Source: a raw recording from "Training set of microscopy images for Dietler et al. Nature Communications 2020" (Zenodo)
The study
The authors gathered phase-contrast images of live budding yeast (Saccharomyces cerevisiae, W303 background) to train YeaZ, a neural network that segments yeast cells. Per the paper's general methods, cells grew in CellASIC microfluidic chips in synthetic complete medium with glucose, galactose or raffinose, and were imaged at 60x with an Orca-Flash4.0 camera.

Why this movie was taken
It is one recording of many, collected to supply varied example images rather than to test one treatment. The collection includes normally growing, cell-cycle-mutant and DNA-damaged cells; which kind this is, the sugar, and any treatment or stimulus times are not recorded. There is no designated control. One greyscale phase-contrast channel, one panel, no fluorescent marker; bright rims around cells are optical phase halos. Five frames in stored order, inferred to be time order; the frame interval, whether it is even, and the real start and end times are unknown. The field is the authors' crop of a larger image, 650 x 700 pixels at about 0.108 µm per pixel (inferred), roughly 70 x 76 µm. Contrast is fixed across frames; no registration was applied, so shifts may be drift.

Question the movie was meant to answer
No specific biological question is recorded. Neutrally: what, if anything, changes in the number, size, shape, position and appearance of the cells across the five frames?

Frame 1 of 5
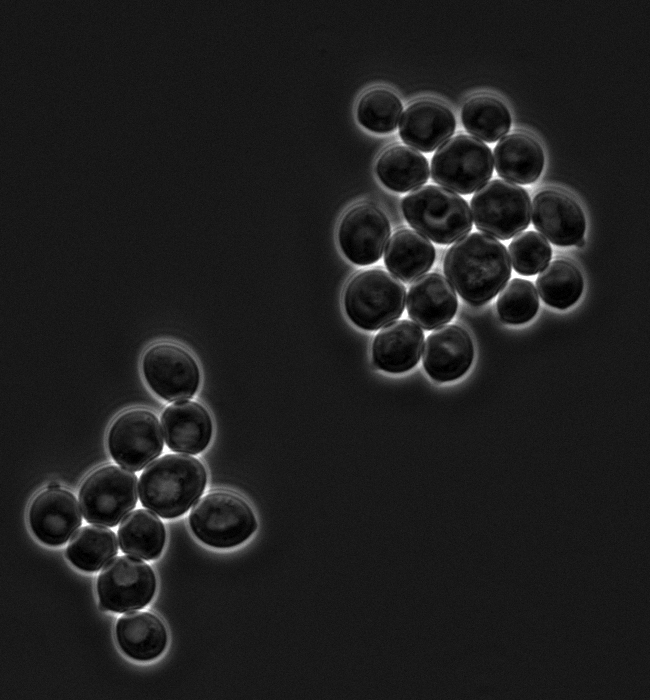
These are two clonal-looking microcolonies of budding yeast, about 19 and 11 cell bodies, probably each grown from one or a few founders and held in a near-single layer by the chip. A yeast cell grows in G1 until it passes Start, when G1 cyclin–Cdk1 activity commits it to DNA replication and Cdc42 polarises actin and secretion to one cortical site. There a bud emerges and takes most of the new growth, until mitosis, cytokinesis and septum cleavage free it as a daughter. No perturbation is recorded, so the frames can test only whether these cells keep growing, budding and separating.

Most cells are rounded, about 4–7 µm across, and lack an obvious medium-sized bud. Several at the colony edges bear a tiny knob or pointed tip, probably buds just emerging. So many nascent buds with so few intermediate ones hints at partial synchrony, perhaps after a G1 delay or release, though mothers and large buds still attached would look like touching cells. Interior cells flatten against neighbours into polygons, showing that turgid walls are pressed together. Paler rounded areas inside many cells are probably vacuoles; the upper central cell of the larger colony has a striking crescent around dark round bodies, perhaps an unusual vacuole. No cell looks lysed, but viability cannot be read directly.

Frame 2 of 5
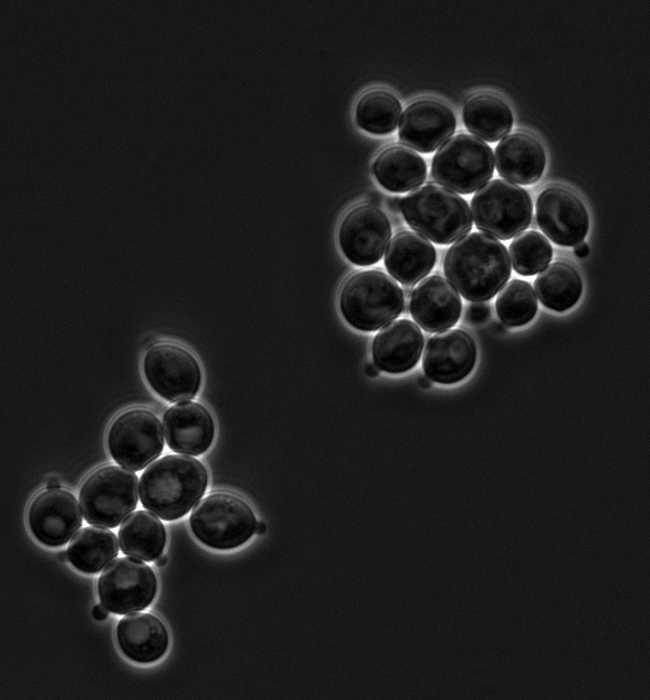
Cells in both colonies have entered the budding phase: the knobs and pointed tips seen earlier on the colony edges have grown into distinct small buds about 1–2 µm across. This confirms they were emerging buds and that these cells are alive and growing. Others, including the large central cell of the bigger colony and two small cells in the other, now show buds where none was clear; about a dozen cells carry a definite or likely one. Some are blurred, probably because they grow out of the focal plane.

Mothers barely enlarge, as expected once Cdc42-polarised actin and secretion send new membrane and wall to the bud, with a septin ring known to mark the neck. So many similarly small buds strengthens the case for partial synchrony, though its cause is unrecorded. At a typical growth rate in glucose this might take some 10–20 minutes, but that is a guess, since the interval is unknown.

In the upper central cell, a different cell from the large budding one, the crescent has given way to fainter rounded outlines. It was probably one passing shape of a vacuole that is still rearranging, although an inclusion moving inside the cell is also possible.

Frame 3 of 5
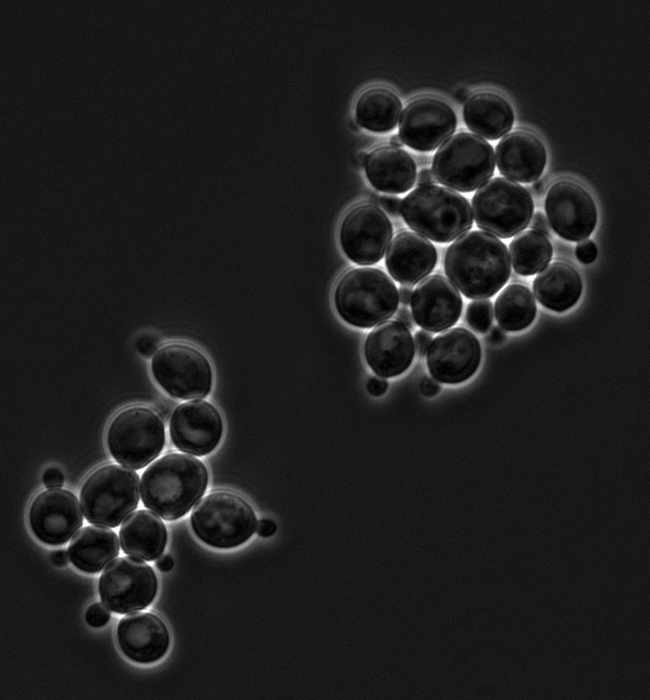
Both colonies are now well into bud growth, and many more cells have passed Start. The edge buds have widened to roughly 2–3 µm while their mothers stay about the same size, as expected when secretion is still directed mainly into the bud. New dark, blurred bodies, probably buds above or below the focal plane, fill gaps between cells in the larger colony, bringing the likely total to a little over twenty. Some cells, such as the lowest in the smaller colony, still show no bud, so any synchrony is partial.

Bud growth also seems to rearrange the colonies. Several outer cells have moved outward by up to about 1 µm where new bodies sit beside them, probably pushed by turgor-driven expansion. The large central cell's bud has become wedge-shaped between its neighbours.

The upper central cell now has a bud growing from its outer side and shows a dark round body inside a bright ring. Its vacuole is probably still changing shape; in other work vacuoles enter buds while these are small (PMC8627559), but a mobile vacuolar inclusion is also possible. No bud has visibly separated.

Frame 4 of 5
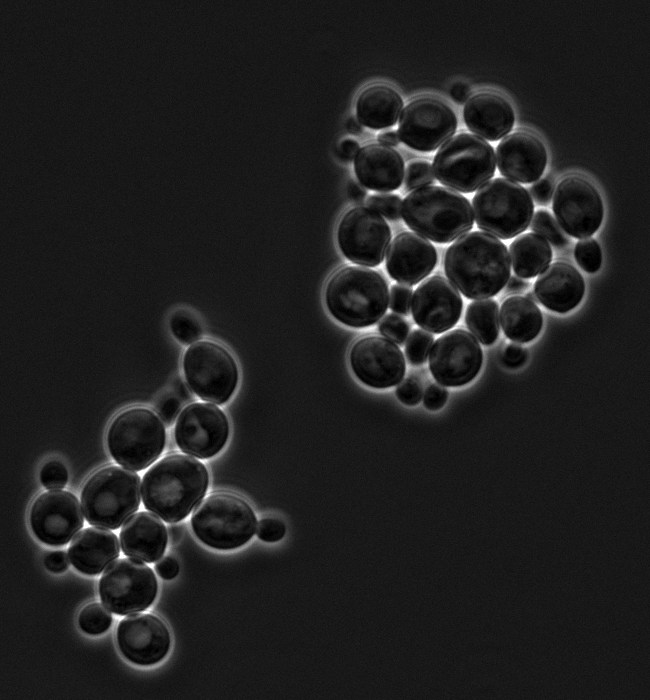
Nearly all the cells are now in the budded phase, and bud growth is reshaping both colonies. Exposed buds have reached roughly 2.5–4 µm while mothers have barely enlarged, so growth is still directed to the daughters. Some buds look slightly oval, and those confined between cells are blocky or wedge-shaped, probably because neighbours press on their young, deformable walls. I count about 25 likely buds, approaching one per mother; the lowest cell of the smaller colony still has no clear bud of its own.

The top cell of that colony has moved about 3 µm and rotated with its bud as new bodies swelled in the cleft below it. The lower-left mother of the larger colony was pushed outward by about 2 µm, and its bud swung beside a neighbour's. Each pair turning together suggests that the necks remain intact; no separation is visible.

The upper central cell's ringed body is now a broader dark oval, and the cell above shows a new curved band, probably remodelling vacuoles, although focus could contribute.

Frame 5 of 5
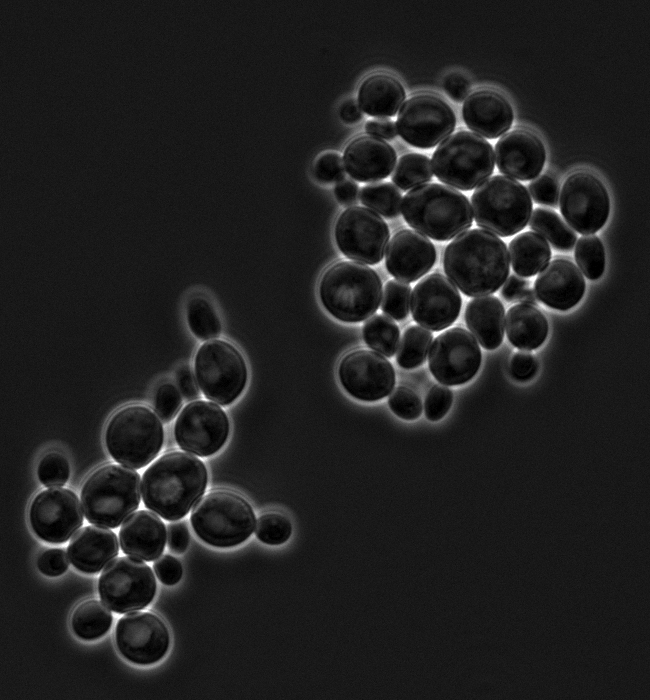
Both colonies continue the same round of bud growth, while the wave of bud emergence seems nearly over: few or no clearly new buds appear. Free buds are now roughly 3–5 µm long while their mothers have barely enlarged, so new membrane and wall still go mainly to the daughters. Most exposed buds are rounded, but the top one in the smaller colony has lengthened without neighbours squeezing it, perhaps reflecting more apical growth. Late or previously out-of-focus buds are now distinct, including one beside the smaller colony's large central cell.

Expanding buds keep wedging the colonies apart. The larger colony's lower-left mother moves outward by about 2 µm, and an upper-left mother is flattened as its bud swings outward. The smaller colony's top mother and bud rotate together, suggesting an intact neck. No daughter visibly separates; without a nuclear marker, mitotic stage is unknown.

The smaller colony's lowest cell still has no bud: the large bud beside it joins the cell above. It keeps swelling evenly instead, now about 7% wider than in the first frame against about 2% for a typical cell here, as expected of a cell still growing in G1.

The upper central cell's dark oval and its neighbour's curved band have given way to paler, rounder areas. Both cells' outlines stay similarly sharp, which favours changeable vacuoles over a general focus shift, although movement in depth inside the cell could contribute.

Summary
Budding yeast commit to division at Start, when G1 cyclin–Cdk1 activity rises. They then use Cdc42-polarised actin and secretion to build a daughter at one site while the mother hardly grows. Here, two microcolonies pass through the budding part of one such cycle. The frame interval is unknown, so times are frame numbers only.

In frame 1, about 30 rounded cells carry at most tiny knobs or tips. By frame 2 these have become buds of about 1–2 µm, confirming growth. By frame 3 many more cells have budded, and exposed buds reach 2–3 µm. By frames 4 and 5 the exposed buds are about 2.5–4 and then 3–5 µm long, with little mother growth, and nearly every mother has a likely bud; few or no new ones appear in frame 5. Buds swelling in clefts push outer cells outward by up to several micrometres, and pairs turn together as if their necks are intact. The smaller colony's lowest cell never buds and instead swells evenly, as a G1 cell would. No daughter visibly separates, and without a nuclear marker mitosis cannot be followed.

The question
The movie answers the descriptive question clearly for number, size, shape and position, and partly for internal appearance. Visible bodies rise from about 30 to about 57 (frames 1 to 5), almost entirely by bud emergence rather than completed division. Buds grow in every interval while mothers change little, the typical outline area rising only about 4% over the movie. Exposed buds stay round to oval; confined ones become blocky or wedge-shaped (frames 3–5). Outer cells are displaced, most obviously in frames 4 and 5. Vacuole-like structures change, but depth and focus limit that reading. No lysis is visible. The movie cannot reveal genotype, sugar, treatment or growth rate, and late or blurred buds make the counts approximate.

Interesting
First, small and large mothers in both colonies bud within a few frames of each other. A larger colony in another crop, apparently from the same field, buds in the same frames, but an isolated pair nearby shows no bud in any frame and one cell of a second pair buds late. In freely cycling cultures, smaller daughters usually stay longer in G1 (PMC2756959), so a G1 delay and release is possible. I am moderately confident of partial synchrony but not of its cause. Imaging Whi5 exit from the nucleus and septin rings, with a known release time and an untreated control, would test it.

Second, the upper central cell of the larger colony shows a crescent, faint outlines, a ringed dark body, a dark oval and then a paler round area, while growing a bud of its own. This could be vacuole remodelling or a moving inclusion. The cell outline stays fairly sharp, and vacuole-like areas also change in the unbudded pair, so neither a general focus shift nor budding need explain it; confidence is low because movement in depth may contribute. Vph1-GFP or FM4-64 z-stacks would separate these.

Third, many visible buds point outward or into gaps. This could reflect inherited bud-site cues, mechanical bias, or simply better visibility at edges; confidence is low. Calcofluor staining of bud scars, tracked lineages and comparison of confined with isolated cells would help.

